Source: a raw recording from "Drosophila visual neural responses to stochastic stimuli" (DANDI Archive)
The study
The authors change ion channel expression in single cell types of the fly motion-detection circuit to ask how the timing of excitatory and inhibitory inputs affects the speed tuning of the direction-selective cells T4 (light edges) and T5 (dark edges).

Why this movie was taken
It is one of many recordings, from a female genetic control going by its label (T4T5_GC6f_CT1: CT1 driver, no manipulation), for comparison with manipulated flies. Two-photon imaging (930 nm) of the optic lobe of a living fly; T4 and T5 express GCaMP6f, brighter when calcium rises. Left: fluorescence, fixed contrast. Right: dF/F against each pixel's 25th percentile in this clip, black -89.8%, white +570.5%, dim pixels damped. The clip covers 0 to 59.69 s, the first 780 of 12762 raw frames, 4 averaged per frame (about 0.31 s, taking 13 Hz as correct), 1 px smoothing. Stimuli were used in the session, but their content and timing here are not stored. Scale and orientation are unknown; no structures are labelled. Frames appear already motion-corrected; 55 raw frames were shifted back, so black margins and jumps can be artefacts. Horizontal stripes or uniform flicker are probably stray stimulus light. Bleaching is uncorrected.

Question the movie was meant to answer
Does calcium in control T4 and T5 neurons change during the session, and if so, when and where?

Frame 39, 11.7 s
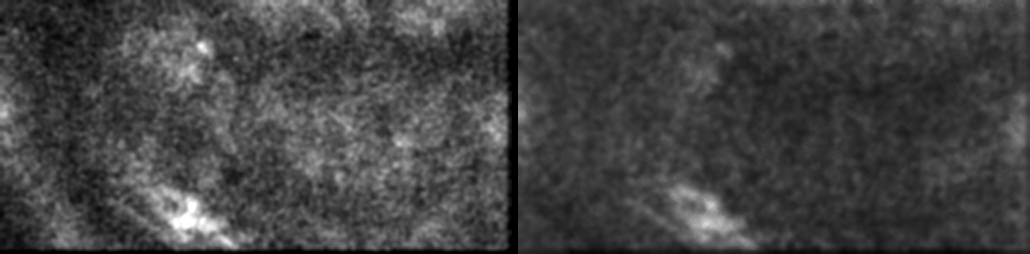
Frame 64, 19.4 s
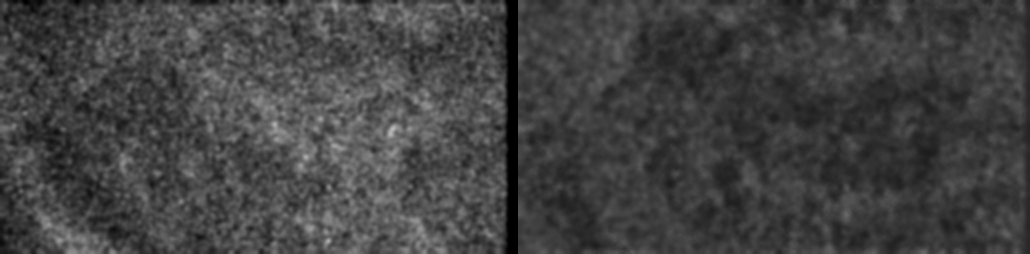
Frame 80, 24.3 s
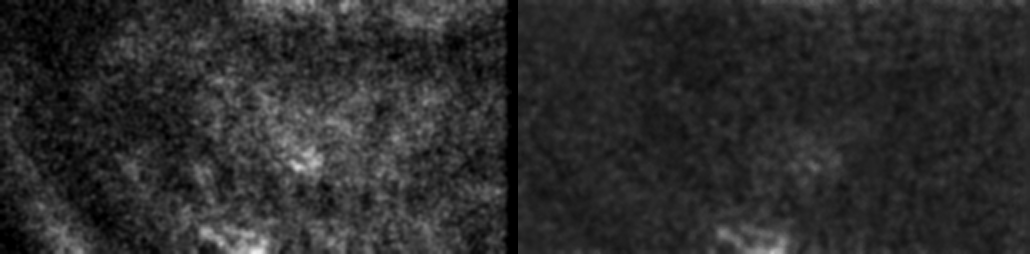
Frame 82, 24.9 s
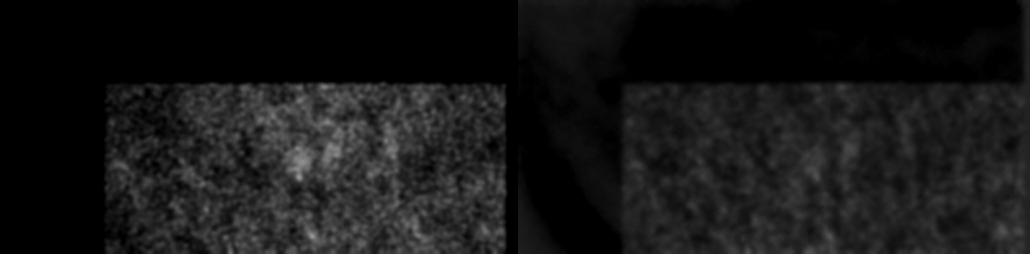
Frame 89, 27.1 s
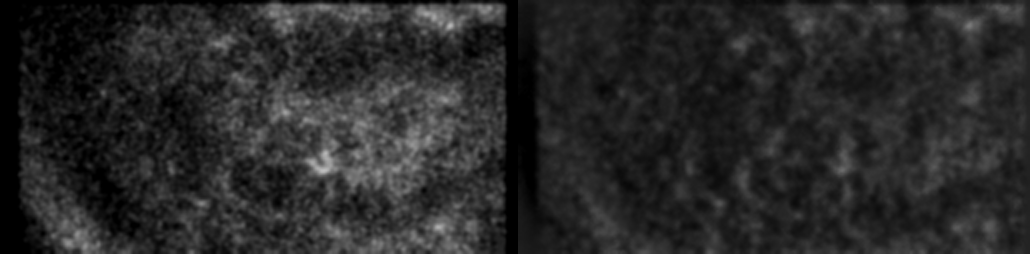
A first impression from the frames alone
One compact site outlasts its neighbours each time the background light starts to climb. Frames: a small spot stays bright at 10.2 s after the wider central group has faded, again at 35.1-35.7 s after the large response, and again at 57.8-58.8 s while the groups around it weaken. It falls at nearly the same place each time and is not distinct on the bright plateaus. All three episodes fall early in a light rise, spaced by roughly one light cycle. The notes treat the 8.3-11.1 s spot as a single event. Knowledge: T4/T5 responses are columnar and GCaMP6f decays within about a second, so persistence suggests continued calcium entry or slow clearance. Inference: one column or terminal may have sustained, luminance-linked drive or weak inhibition. Tissue movement at 35 s and focus drift near 58 s weaken the match.

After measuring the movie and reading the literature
One fly-brain spot glows long, twice, after neighbours
In one fly's motion-detecting cells, a small spot brightened at nearly the same place in three of three light cycles and, in the two cycles where this can be judged, stayed bright for about three seconds, after the active tissue close to it had faded; why it lasts is untested.

The cause of this spot's persistence is untested: no stimulus file or later cycles were available. What is seen comes from one fly and three light rises.

A compact spot in the T4/T5 field brightens in 3 of 3 rises. Its maximum lies near (291,144) in each, although it wanders by up to about 9 px in the last second and a half of cycle 3; surrounding tissue co-registers within a few pixels. Each onset falls 1.6-2.0 s before the half-rise of the light. In cycle 2 it precedes any measurable brightening. The light cycle is shared with other flies, so it belongs to the stimulus protocol. The spot's trace correlates with itself at 24.3 s at 0.79 over the rises and 0.59 over the clip, above all 91 circular shifts, which are not independent.

Does it outlast its neighbours? Within 60 px, none of 5 active discs in cycle 1 and none of 14 in cycle 2 ended with or after the spot; one of the 14 lasted longer overall. In cycle 3 no nearby disc was active and motion cut the episode short, so that cycle cannot be judged. Over the whole field the claim fails: 8 of 16, 11 of 52 and 6 of 11 active discs ended with or after it. Those in cycle 1 include groups that were activated later, such as the lower-left one. The claim therefore narrows to the immediate surroundings in 2 of 3 cycles. By the same score the spot falls below the 5-sd cut in two cycles.

Why it lasts is inference. After a short burst at 12.9 s, in which the spot has its own maximum, it decays with tau 0.35-0.52 s; after the long episodes it takes 0.79-1.08 s. Fixed slow clearance is therefore unlikely, but load-dependent clearance is not excluded. Continued drive through its receptive field is simplest. The nearest opened paper, PMC6917495, shows that T5 voltage responses are plateau-like on one side of the receptive field and brief on the other. C2 or C3 block enlarges T4 flash responses (PMC13211874), but inhibition was not tested here.

Processing: four-frame averaging limits durations to about 0.3 s and could merge separate events or cells. One imaging plane cannot separate overlapping terminals. Saturation hides the spot's size and shape at 33.8-34.8 s. The excerpt holds about 2.5 cycles, and the site was chosen from it. Stored shifts do not explain cycle 1 but blur cycle 2 and end cycle 3. No comparable site appeared in 5 other movies, 4 informative, which different planes or receptive fields would also explain. What is left as new is one example with ordinary explanations.

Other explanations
(a) Slow or load-dependent calcium clearance at the site. For: tau 0.79-1.08 s after long episodes. Against: tau 0.35-0.52 s in the same region after the short burst; several peaks within the plateau (8.9, 10.2 s). About 10%. (b) Weak local inhibition or sustained luminance-linked input. For: repeated long drive at one place. Against: near ring level on bright plateaus, so not steady luminance coding. Inhibition untested. About 10%. (c) Several overlapping terminals with staggered timing. For: stretched shape and position changes in frames 187-192. Untestable at 0.31 s per frame. About 10%. (d) Focus or lateral drift. For: top-margin brightness is lower in cycles 2-3 and frames 113-114 are displaced. Against: spot contrast correlates -0.20 with top and 0.01 with left margin; co-registration within a few pixels. About 3%. (e) Chance choice of a site from the same clip. For: chosen after viewing, 2.5 cycles, z below 5 in two cycles. Against: checks. About 2%.

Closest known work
Nearest opened: PMC6917495 (passages). T5 whole-cell recordings: long flashes on the leading side of the receptive field give a plateau-like depolarisation, on the trailing side a rapidly decaying one. Same: response duration differs with receptive-field position. Differs: voltage, identified T5 cells, known 40-160 ms flashes. PMC13211874 (opened, passages): GCaMP6f in T4/T5 terminals; controls hardly respond to full-field flashes, while blocking C2 or C3 gives strong T4 ON responses that tend to decay slower after C3 block. Same: cells and sensor. Differs: population averages and manipulated flies. PMC5582866 (opened, passages): T4/T5 calcium responses to edges and flicker; no persistent site in the passages read. PMC5047565 (opened, passages): regions of T4/T5 terminals with different direction preference, not duration. PMC9474608: source, not opened. Left as new: only one example of a long-lasting, phase-repeating site in one control fly.

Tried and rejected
A check discarded: a parallel script overwrote its input, so intensities were converted twice; a check repeats it. A check's duration counts discarded because their threshold excluded the known spot; a check reruns them. Checks stopped at indexing errors after printing the values used; checks finish the work. 'Triggered by the light starting to climb' rejected: in cycle 2 the spot leads. 'One site outlasts all others' rejected: upper-left tissue ends later or lasts longer in cycles 2 and 3. Checked that the spot itself, not only its bright neighbour, took part at 12.9 s. Cannot be run here: stimulus alignment and later raw cycles.

